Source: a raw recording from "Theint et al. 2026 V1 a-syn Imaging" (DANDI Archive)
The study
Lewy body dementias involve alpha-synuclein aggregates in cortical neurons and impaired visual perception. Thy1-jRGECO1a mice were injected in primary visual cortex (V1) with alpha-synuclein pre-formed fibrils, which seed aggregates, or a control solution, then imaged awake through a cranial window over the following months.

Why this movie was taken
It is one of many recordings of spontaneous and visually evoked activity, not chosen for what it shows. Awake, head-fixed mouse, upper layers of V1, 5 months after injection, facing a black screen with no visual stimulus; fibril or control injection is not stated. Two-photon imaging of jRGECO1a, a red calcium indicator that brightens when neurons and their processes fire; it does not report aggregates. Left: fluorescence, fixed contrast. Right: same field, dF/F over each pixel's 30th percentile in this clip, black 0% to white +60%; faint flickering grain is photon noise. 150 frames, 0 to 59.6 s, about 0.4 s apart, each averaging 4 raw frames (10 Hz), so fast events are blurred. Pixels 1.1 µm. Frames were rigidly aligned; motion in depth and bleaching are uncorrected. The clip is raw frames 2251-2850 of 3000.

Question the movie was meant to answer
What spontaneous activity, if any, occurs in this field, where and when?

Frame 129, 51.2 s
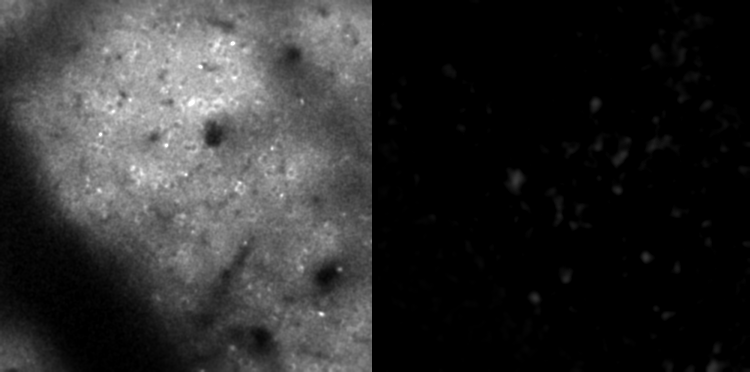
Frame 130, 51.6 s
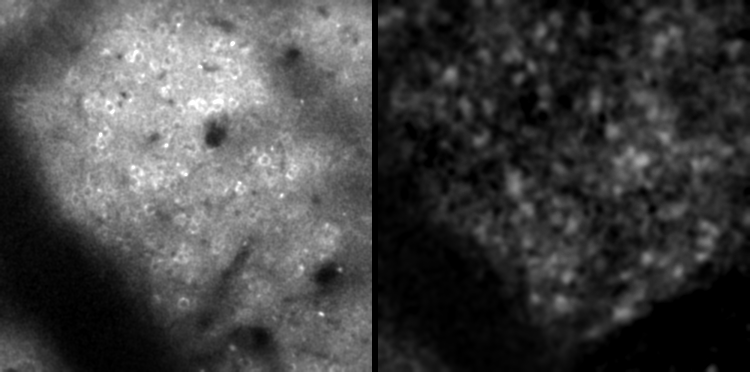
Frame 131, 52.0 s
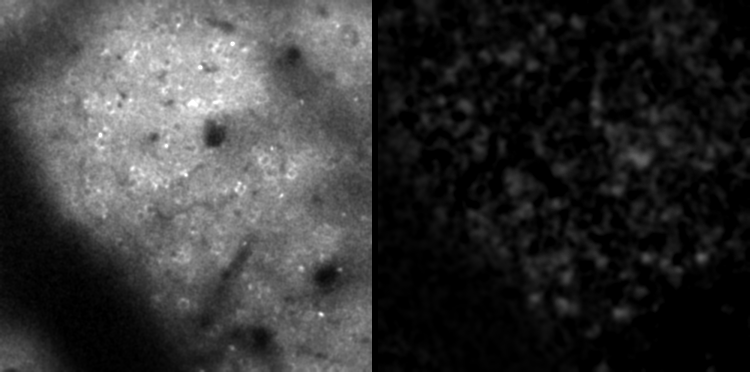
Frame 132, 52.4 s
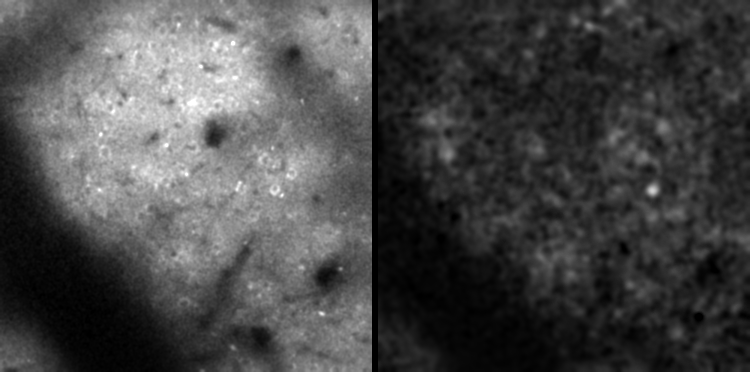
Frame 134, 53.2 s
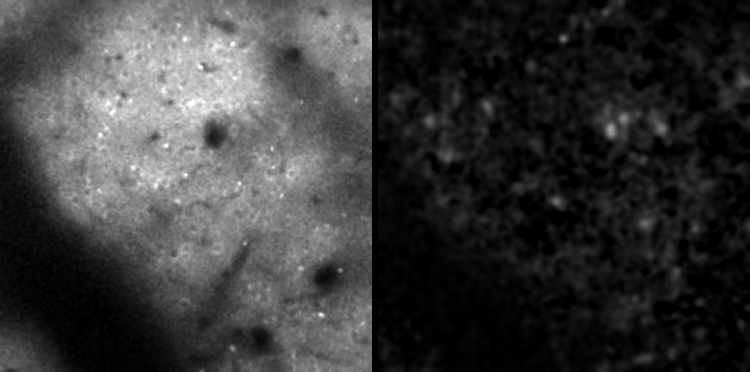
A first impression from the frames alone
One neuron shifts from occasional to clustered firing around a brain-movement episode. Seen: the cell brightens near 0.4, 38.0, 41.6 and 49.2 s, then three times in the last 6 s (54.0, 57.2-57.6 and 59.6 s) while most neighbours stay dark. The tissue moved in depth at 51.6-53.2 s. Inference: the animal moved or became aroused and this cell followed that state, or it is unusually excitable and its timing was chance. The 49.2 s event comes before the movement, and the plane may have stayed slightly different afterwards, which could enlarge later signals. The steady ring below argues against focus alone.

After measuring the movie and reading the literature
One neuron's late firing cluster fits chance
One nerve cell in a mouse's visual cortex really does flash about seven times in a minute, three of them near the end, but it became active 14 seconds before the brain disturbance, and finding one such cell among 76 active ones is what chance would give.

The test that would decide the claim, aligning this cell's firing to running or pupil across the full 3000 frames, could not be run: the record lists no behaviour trace and only this minute was available. The tests that could be run do not support a shift tied to the disturbance.

The activity itself is real. A triangular soma right of centre brightens at about 0.4, 38.0, 41.6, 49.2, 54.0, 57.2 and 59.6 s, by 17-31% after neuropil subtraction. Four events are strong; those at 0.4, 41.6 and 57.2 s are near threshold. Each difference image shows the same cell body, and in three strong events a faint process. The steady ring cell does not share these rises.

Near 51.6 s the field jumps in brightness, a corner darkens along a sharp edge, and the pattern correlation reaches its lowest value. In frames 129-132, 27 of 76 detected sites have onsets, so depth motion and a population burst cannot be separated. The target is quiet then and fires 2.4 s later.

Its change in rate came earlier. No frame from 0.8 to 37.2 s passes threshold; three events precede the disturbance and three follow. Given the onset at 38 s, three or more of six events in the last 8.4 s happens 42% of the time. The target is the only one of 76 active cells with a late cluster by our criterion, and shuffling gives about one. Similar runs occur in 13 of 76 cells here and 14-31 cells in each of four other movies.

Several measurements go the other way. The 37.6 s silence is unlikely for a constant rate (0.6%), so this neuron's rate varied. Population onsets were higher afterwards (2.28 against 1.59 per frame). Counting from frame 129, 12 of 76 cells gained against 6.7 expected (p 0.031), but this disappears from frame 131 on. The local pattern dips at two events, even with the cell excluded, although it hardly follows the cell's trace over the clip (-0.14). Later events are no larger than the one at 38 s and there is no step before them, which argues against focus.

Four-frame averaging and the baseline choice cannot create these cell-shaped events; cutting the recording to 60 s could create the apparent contrast. Sustained post-fidget firing is published with measured behaviour (PMC9512619), and nothing here adds to it. The source paper could not be opened. Seen: one intermittently active neuron. Untested: why it fired when it did.

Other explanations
1) Movement- or arousal-linked sustained firing, about 17%. For: 27 of 76 sites have onsets during the disturbance, the population rate afterwards is 2.28 against 1.59 onsets per frame before, and this cell fires 2.4 s later. If the window starts at the disturbance itself (frame 129), 12 of 76 cells show at least 2 onsets at more than 3x their earlier rate against 6.7 expected, p 0.031; this falls to 7 of 76 against 6.5 (p 0.48) from frame 131, so the excess is the burst itself, not sustained firing. Against: bout began at 38 s; cell silent in the burst; a single episode; no behaviour trace. 2) Focus change enlarging later signals, about 8%. For: local pattern correlation, target excluded, dips at frames 96 (-2.5 SD), 136 (-1.4) and 137 (-1.5), and the dips persist with a 30 px exclusion, so they are not only the cell's own light; resting soma after the disturbance 831 against 777 before, ring 819 against 798. Against: over the whole clip target and local pattern correlate only -0.14 (13-15% of time shifts as extreme); no step in frames 132-134 before the first late event, so the higher rest fits decay after events; late amplitudes 0.20-0.31 do not exceed earlier ones 0.17-0.31; resting local pattern before/after correlates 0.941, two early blocks 0.919. 3) Pathologically excitable cell, about 3%: injection group and aggregate state unknown, untestable here.

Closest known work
Nearest: PMC9512619 (opened at passages). Mouse visual cortex neurons around spontaneous fidgets: active 12%, phasic 13.9%, depressed 21.3%, neutral 52.8%. Same: cells whose activity stays raised after a movement. Different: 144 sessions with timed behaviour, against one episode without behaviour here. Nothing is left as new. PMC5030095 (opened at passages): in darkness 28% of V1 L2/3 excitatory cells were locomotion responsive, 47% with visual stimulation; running was measured there. PMC8643497 (opened at passages): raised spontaneous activity in somatosensory cortex after fibril seeding in striatum; group-level, different area. PMC7318612 (opened at passages): axial shifts in V1 can mimic signals, chiefly in structures as small as synapses; here a soma. PMC12324519: source, not openable.

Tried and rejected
Band-wise motion first failed on a library argument, redone in a check. Blank columns at the panel edge gave no alignment information. Cell simply moving into focus after the disturbance: no step in frames 132-134, unchanged local pattern. Field-wide lasting shift to clustered firing: 1 of 76 with 3 or more late onsets, 0.75-1.1 expected; with 2 or more, 6-7 of 76 against 5.7-6.5. Processing: averaging 4 frames blurs and may merge fast events, and the 30th-percentile baseline scales amplitude, but neither makes cell-shaped events in one soma. The 60 s excerpt matters most: it ends at frame 150 during the last event and shows one disturbance, so the apparent before/after contrast can come from where the clip was cut. Detector check: 272 upward against 4 downward crossings in 76 cells.

